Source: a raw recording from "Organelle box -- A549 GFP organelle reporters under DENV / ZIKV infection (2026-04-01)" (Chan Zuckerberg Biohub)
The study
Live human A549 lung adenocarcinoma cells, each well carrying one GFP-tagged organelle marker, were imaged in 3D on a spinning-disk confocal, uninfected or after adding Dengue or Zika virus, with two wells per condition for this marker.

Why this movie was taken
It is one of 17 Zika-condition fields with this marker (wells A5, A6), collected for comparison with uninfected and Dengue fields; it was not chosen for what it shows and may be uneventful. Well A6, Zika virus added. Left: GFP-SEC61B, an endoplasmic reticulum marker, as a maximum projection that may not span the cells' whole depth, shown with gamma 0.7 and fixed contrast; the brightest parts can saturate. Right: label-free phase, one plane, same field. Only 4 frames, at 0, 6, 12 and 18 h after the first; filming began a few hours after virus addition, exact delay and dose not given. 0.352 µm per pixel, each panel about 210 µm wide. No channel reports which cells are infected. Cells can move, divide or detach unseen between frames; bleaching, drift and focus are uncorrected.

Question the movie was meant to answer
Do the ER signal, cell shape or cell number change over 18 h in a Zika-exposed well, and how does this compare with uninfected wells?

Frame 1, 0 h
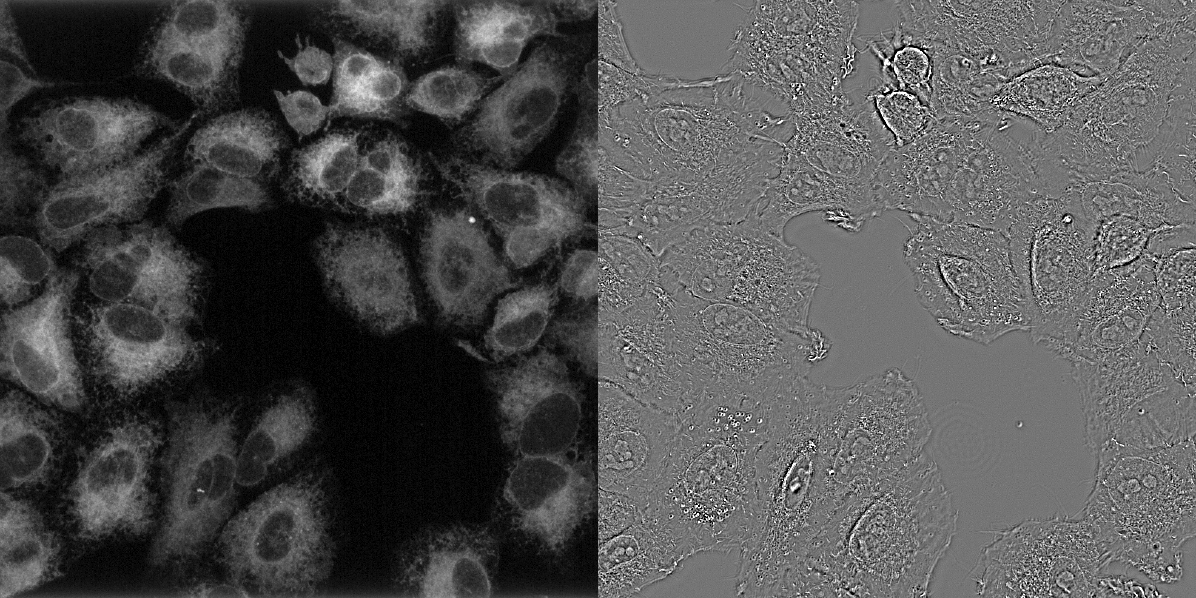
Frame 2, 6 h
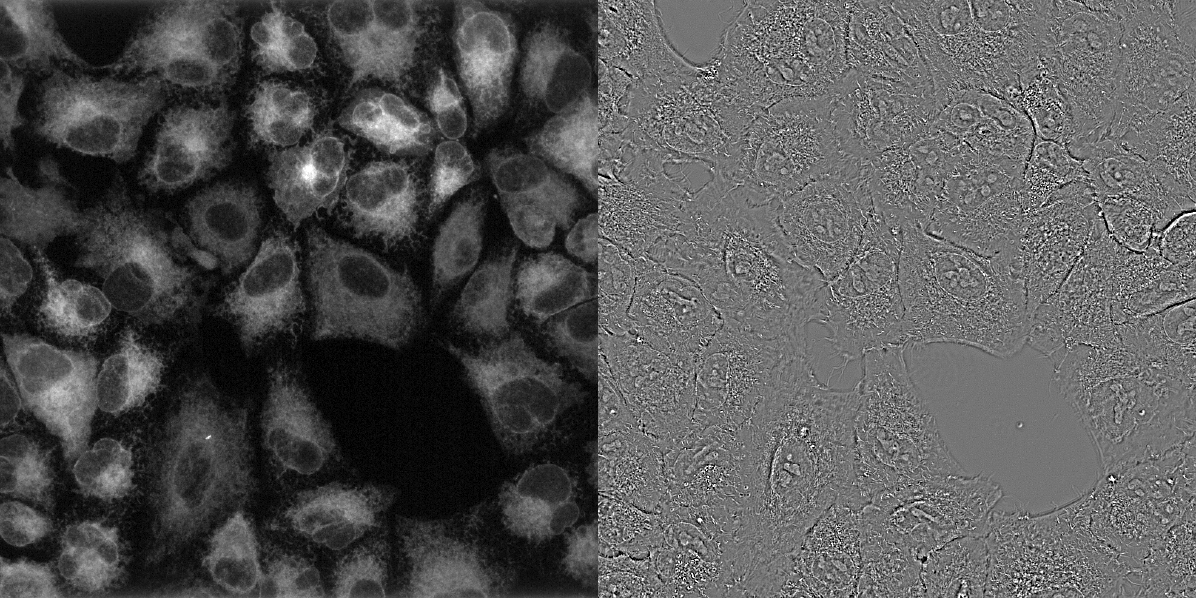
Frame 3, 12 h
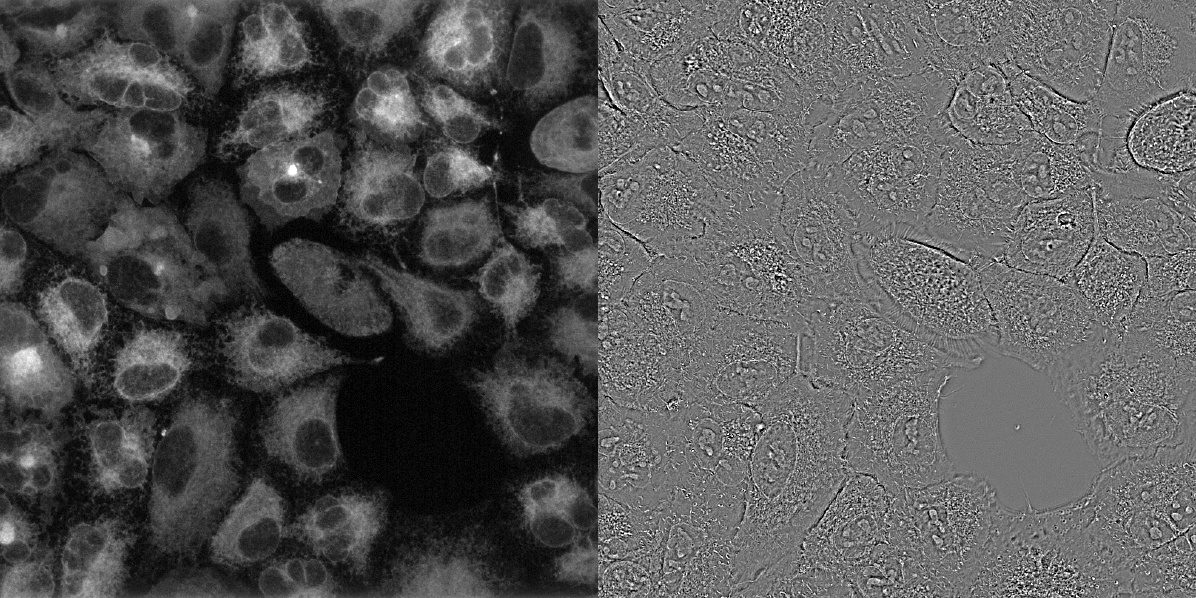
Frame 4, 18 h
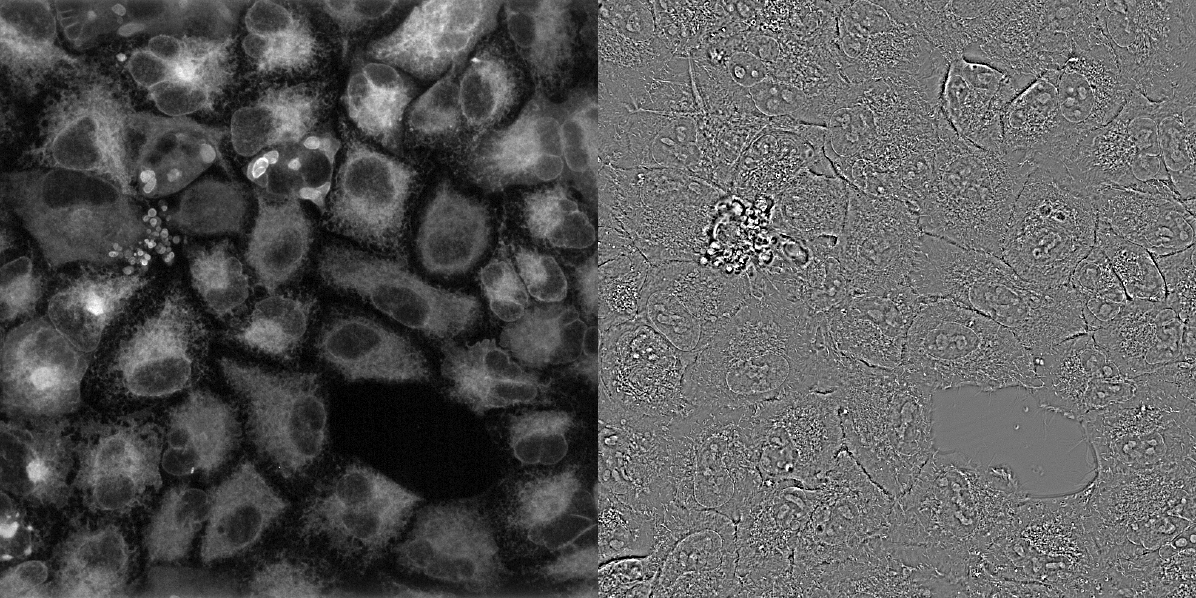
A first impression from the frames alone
One ER focus tightens between the nuclei, then several large bodies, one ring-like, replace it as the surrounding ER is depleted. Seen: a bright focus beside a lobed nucleus at 6 h is compact between two nuclear profiles at 12 h, with a tiny extra spot. At 18 h the apparently same cell has several rounded bodies spread around large dark profiles, and little SEC61B elsewhere. Known: flaviviruses remodel ER near the nucleus, and GFP-tagged ER membrane proteins can form stacked whorls (organised smooth ER) when membranes zipper together. Inference: the ER may condense first and then break up or disperse, as if a central hold were lost. The ring could be a whorl, a swollen cisterna, or envelope around a micronucleus.

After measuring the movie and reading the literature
Zika-exposed cells end with ring-shaped ER bodies
In one Zika-exposed lung-cancer cell a bright clump of endoplasmic reticulum beside two nuclei shrinks and is then joined by several large bodies, at least one rim-bright; by eye 4 such cells were found in 3 of 3 Zika fields and none in 2 uninfected fields or 1 Dengue field.

First, what failed or could not be run. Infection, DNA, ER continuity and cell death have no marker here. An automatic ring detector missed the very ring it should find, so ring cells are counted by eye, unblinded.

What is seen. At 6 h a cell with a lobed or double nucleus carries a bright SEC61B focus. By 12 h it is smaller at 6 of 6 thresholds and lies between two nuclei. At 18 h a cell at the same place, again with two nuclei containing nucleoli, has several bright bodies of 11 to 49 µm², the largest a group of ovals with bright rims. Two parts of the first account need changing. A compact body remains between the nuclei, so the focus is joined rather than simply replaced. And the surrounding ER is about 16% dimmer, not emptied.

How often. By eye, 4 ring-bearing cells occur in 3 of 3 Zika fields from both wells, 0 in 2 uninfected fields and 0 in 1 Dengue field. Of the three that can be followed back, 3 of 3 had a small focus at 12 h and kept a central body at 18 h. The reverse does not hold. In the main movie about 1 of 6 foci picked out at 12 h gave rings by 18 h and 3 stayed as foci; in ZIKV2_4 about 1 of 5 gave rings. A focus is therefore not enough within six hours.

Compact ER blobs at 18 h number 11, 16 and 24 in Zika, 35 in Dengue, and 1 and 3 in uninfected fields; at a looser threshold the difference disappears, and some detections are debris. Dengue has the most blobs but no clear rings. One field cannot make that a virus difference.

Meaning. The focus fits known biology: Zika gathers ER into perinuclear replication compartments in live HeLa cells, the nearest paper opened, and replication membranes cluster like an aggresome in A549 cells. The late bodies fit ER-derived vacuolation reported for Zika (review). I put late cytopathic conversion of ER into dilated or vesiculated bodies at about 60%. Whorls, general dying-cell change and break-up of the focus remain possible; micronuclei are unlikely. All of this is inference.

Projection can fill or stack bodies, so hollow and solid cannot be told apart. It would not explain the phase outline, the recurrence or the order in time.

What may be new is only the order, with a persisting central remnant, in three cells. More control and Dengue fields scored blind, faster imaging, a viral stain, a death dye and electron microscopy would test it.

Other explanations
1. The focus itself breaks up and scatters, about 10%. For: time order. Against: a central body persists in 3 of 3 traceable ring cells. Not excluded: part of it could bud off in the unseen 6 h.
2. ER whorls, with or without help from the GFP tag, about 13%. For: bright, rounded, rim-bright; light microscopy cannot exclude them. Against tag alone: 0 ring cells in 2 uninfected fields, including one with higher mean signal (0.178 v 0.153 at 18 h), but per-cell expression was not matched.
3. General dying-cell ER change unrelated to infection, about 10%. For: rounded smooth cells and debris clusters nearby. Against: none in the 2 uninfected fields, which are less crowded with few dying cells.
4. Different cell, overlapping neighbour or engulfed debris, about 5%. Against: two nuclei with nucleoli at the same place; recurrence.
5. Micronuclear envelope, about 2%. Against: bodies are filled with ER signal; uninfected lobed nuclei have thin rims and dark centres. No DNA dye.
6. Display or focus artefact, <2%.

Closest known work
NEAREST OPENED: PMC10754076. Live ZIKV-infected HeLa: ER clusters grow, merge and converge into perinuclear main replication compartments while the remaining ER becomes sparser; division rarely recorded. Same: perinuclear ER focus with sparser ER. Differs: other cell line and reporter, viral proteins stained, no ring-body stage in the passages read.
PMC6971992 (review, opened at passages): summarises Monel et al. 2017, time-lapse and EM of ER-derived vacuoles and paraptosis-like death in Zika-infected cells. Same: large late ER-bounded bodies. Differs: extensive vacuolation rather than a few bright bodies with a central remnant. Monel itself not found or opened.
PMC13288479 (opened at passages): WNV/ZIKV replication vesicles cluster at the microtubule-organising centre in A549 as an aggresome. Same cell line and focus-like clustering. Differs: immunostaining; no ring bodies in the passages read.
PMC9640912 (opened at passages): live ER reporter in Dengue infection, ER expansion; no ring bodies in the passages seen.
Abstracts only: PMC7708840, dense central ER matrix; PMC9555206 and PMC7697661, Zika-induced vacuoles in neural progenitors.
LEFT AS NEW: at most the order focus, compact focus, then few rim-bright bodies with a central remnant.

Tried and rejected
Ring detector (filled holes): failed its positive control, so not used for or against. Vacuole reading of the dark profiles: rejected, nucleoli inside. Strong ER depletion: not supported, about -16%. Blobs >2x local mean: no clear separation (Zika 104, 107, 153; Dengue 89; uninfected 85, 90); at >2.5x Zika 36, 49, 49, Dengue 63, uninfected 17, 30; >4x gives Zika 4, 5, 4, Dengue 7, uninfected 0, 0. Backtracking to 0 h failed. 'Focus always leads to rings': rejected, most foci do not within 6 h.
Raw-data processing: max projection can add signal from above and below, filling a hollow body or stacking separate ovals, and may miss part of the cell depth; gamma and clipping exaggerate bright bodies. None would create the phase outline, the recurrence or the 6-18 h change, but hollow v solid cannot be settled. Fields were not random: 5 of the listed movies opened, and ring cells were searched for after seeing the first.

